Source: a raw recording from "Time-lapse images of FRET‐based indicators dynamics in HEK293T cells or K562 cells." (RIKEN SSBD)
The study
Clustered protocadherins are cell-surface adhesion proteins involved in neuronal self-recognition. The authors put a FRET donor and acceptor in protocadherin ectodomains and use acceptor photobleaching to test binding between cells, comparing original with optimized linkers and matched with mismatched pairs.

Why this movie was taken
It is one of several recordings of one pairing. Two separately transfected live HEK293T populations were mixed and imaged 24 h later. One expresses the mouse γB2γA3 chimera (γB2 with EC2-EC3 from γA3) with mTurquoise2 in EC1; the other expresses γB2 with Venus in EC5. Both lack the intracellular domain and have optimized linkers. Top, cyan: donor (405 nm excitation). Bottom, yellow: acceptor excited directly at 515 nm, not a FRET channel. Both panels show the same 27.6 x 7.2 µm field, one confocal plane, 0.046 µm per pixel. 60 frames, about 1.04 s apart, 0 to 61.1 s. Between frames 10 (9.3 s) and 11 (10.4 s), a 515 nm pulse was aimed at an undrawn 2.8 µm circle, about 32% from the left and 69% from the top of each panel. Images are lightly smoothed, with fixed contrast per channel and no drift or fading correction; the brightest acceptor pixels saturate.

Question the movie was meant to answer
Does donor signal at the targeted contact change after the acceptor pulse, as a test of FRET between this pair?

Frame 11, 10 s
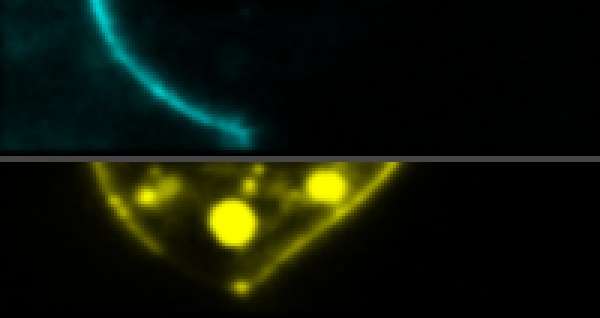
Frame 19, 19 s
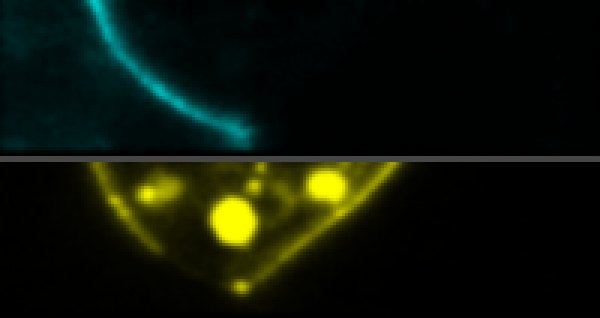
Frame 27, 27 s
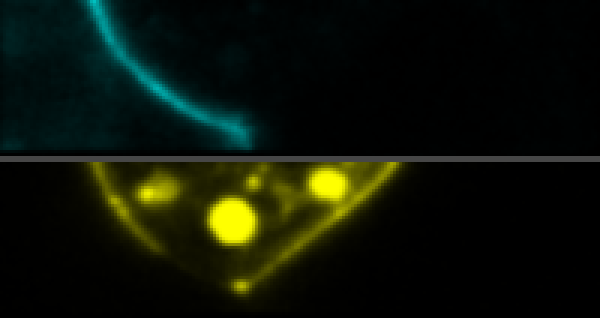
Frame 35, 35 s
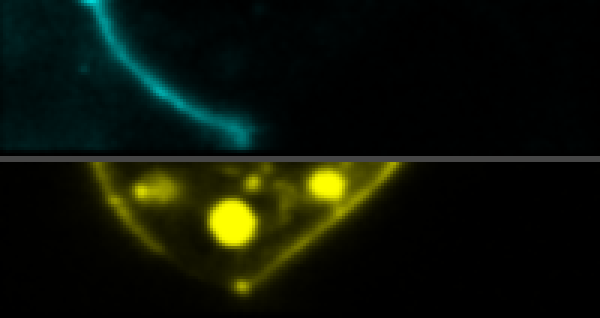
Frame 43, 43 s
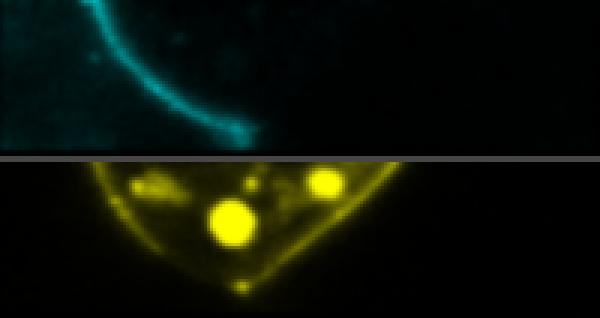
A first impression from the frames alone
Tailless γB2 barely refills a few-micrometre gap in 51 s and the bleach boundary stays fairly sharp. Seen: the surviving Venus line ends at nearly the same place from 10 s to 61 s, and the gap regains only about a tenth after allowing for fading (earlier notes). Known: a membrane protein diffusing at about 0.1 µm²/s would have spread the boundary by roughly 3 µm. γB2 has no intracellular domain here, so direct tail anchoring cannot hold it. Inference: ectodomain cis-assembly, packing in the narrow intercellular cleft or glycan crowding immobilises it. Because this pair shows no FRET and matched contacts recover no faster, matched trans binding is not needed. Ectodomain cis-assembly that slows γB2 without a matched partner would be an informative property of these proteins.

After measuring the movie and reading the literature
Tailless protocadherin barely moves within cell contacts
After fluorescent protocadherin lacking its intracellular tail was bleached in a 3 µm stretch of cell contact, almost none moved back along the membrane in 50 seconds in five of six movies, including contacts whose neighbour carried a non-matching partner; what holds it, and whether it is slow outside contacts too, is untested.

No movie here bleaches free membrane, an inert membrane Venus or a cis mutant, so why the protein is immobile cannot be tested. That it is nearly immobile at these contacts can be.

Clustered protocadherins meet across contacts through their ectodomains. Here γB2-Venus without its intracellular domain faces a chimera it should not recognise, and the bleaching pulse doubles as a mobility experiment.

In the main movie the surviving Venus ends at 4.68 µm just after the pulse and 4.65 µm 50 s later; its edge widens only from 0.48 to 0.60 µm. Fitted diffusion is 0.0026 µm²/s upstream and 0.0006 at the tip, and the fit recovers faster synthetic diffusion correctly. The reported regain of a tenth is real as a number but is not membrane refilling. Once diffuse intracellular or out-of-focus signal is separated, the membrane line regains 0.6% of its loss, while injected recoveries of 5 and 15% are read back as 5.4 and 15.4%. Diffuse signal in the same place does rise.

Five of six movies behave this way: three of four mismatched contacts and two of two matched ones, with line recovery between -3% and 1.6%. One mismatched contact is different: 6% recovery and spreading boundaries, on patchy, strongly fading membrane. Line fits would also permit a minor mobile pool, about a fifth in the main movie. Smoothing would widen a boundary rather than preserve it.

Two inferences follow. The deleted tail cannot be the direct anchor. Matched trans binding seems unnecessary: donor rises at most 4% in the mismatched gaps but 21 and 45% in the matched ones, and the main contact shows no Venus enrichment (0.90, against 1.89 and 2.67 in matched contacts). However, one mismatched contact looks about 1.3 times brighter than its low-donor side, and missing FRET is not proof of no binding.

Cis assembly through the ectodomain is plausible, not shown. The nearest paper opened finds tailless γB4 in cis-dependent ordered arrays at HEK293 contacts (PMC11830823), but in matched pairs. LI-cadherin stays mobile in HEK293 contacts (0.124 µm²/s), so contact alone need not freeze a cadherin. General slowness on the whole membrane, cleft crowding and photodamage remain open.

The source paper (PMC8593154) probably shows the unrecovered Venus trace for matched pairs in Fig. 2d but does not discuss mobility. What remains new is the mobility measurement and its persistence at mismatched contacts. Bleaching a lone γB2-Venus cell, a cis-interface mutant and lipid-anchored Venus would decide.

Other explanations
Rivals overlap; probabilities do not sum to 1.
1. Slow everywhere on the membrane, contact irrelevant (about 35%). For: Venus is not enriched at 2 of 4 mismatched contacts (main 0.90, 190417_04 0.92); the free edge's intensity pattern persists (correlation 0.88 against 0.98 at the contact). Against: nothing decisive; no usable free-membrane bleach.
2. Packing or glycan crowding in the cleft, or endogenous adhesion proteins (about 25%). For: 24 h contacts. Against: LI-cadherin diffuses at 0.124 µm²/s in HEK293 contacts (PMC3478510), so contact alone need not immobilise.
3. Residual trans binding without FRET (about 10-15%). For: 190415_03 is about 1.3 times brighter at the contact (187) than on its low-donor side (146), no background subtraction. Against: source cells with mismatched pairs segregate.
4. Photodamage or crosslinking by the full-power pulse (about 7%). Against: haze recovers inside the same circle in 5 of 6 movies; but that is a different pool, so not excluded.
5. Cool imaging: temperature unknown; expected to slow diffusion a few fold only (inference).
6. Analysis artefact: made unlikely by synthetic and injected controls.

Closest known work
Nearest: PMC11830823 (opened, parts): γB4 without its intracellular domain forms ordered, EC5- and cis-dependent arrays at HEK293 contacts. Same tailless class; EM of matched contacts, no mobility in passages read. Left as new: a mobility measurement on tailless γB2/chimera, and static behaviour at mismatched contacts.
PMC8593154 (opened): source; same bleaches, Venus traces plotted for matched pairs, mobility not discussed.
PMC3478510 (opened, passages): FRAP of LI-cadherin at HEK293 contacts, fully mobile, D=0.124 µm²/s; cites up to 90% immobile E-cadherin in plaques. So near-immobility of an adhesion protein at contacts is a known kind of behaviour.
PMC4728362 (opened, parts): E-cadherin deletion FRAP; only the tail could independently slow diffusion, yet a mutant without EC1 and tail kept a 31% immobile fraction. Different protein; contrasts with near-total immobility without a tail.
PMC4660814, PMC10544333 (opened, word search only): no FRAP or photobleaching text found.
PMC8901172, PMC5106212 (search abstracts only): cis/trans chain model and cis interfaces.

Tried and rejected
Recovery of 'a tenth' as membrane exchange: rejected, haze. Over-correction of fading: raw boundary equally static; contact and free-edge fade agree at 0.72 and 0.65. Insensitive method: synthetic D and injected recovery read back correctly. Smoothing or averaging: the Gaussian smoothing and interpolation widen an edge and cannot hold it sharp; a single plane leaves out-of-plane movement unseen, but refilling from there would still brighten the line.
Measurements against the reading: 190417_04 spreading and 0.061 recovery; 35-41% mobile there, 16-21% in main, about 15% in 190417_02 in line fits; main line-only width 0.40 to 0.72 µm; negative recovery in 190417_02; haze falls rather than rises in matched 190417_03, so the internal control works in 5 of 6 movies; some enrichment in mismatched 190415_03.
Not usable: free-edge boundary in 190415_03 (sloping, dim); free-edge pattern persistence (does not measure diffusion). Protocadherin FRAP searches found nothing, titles and abstracts only.

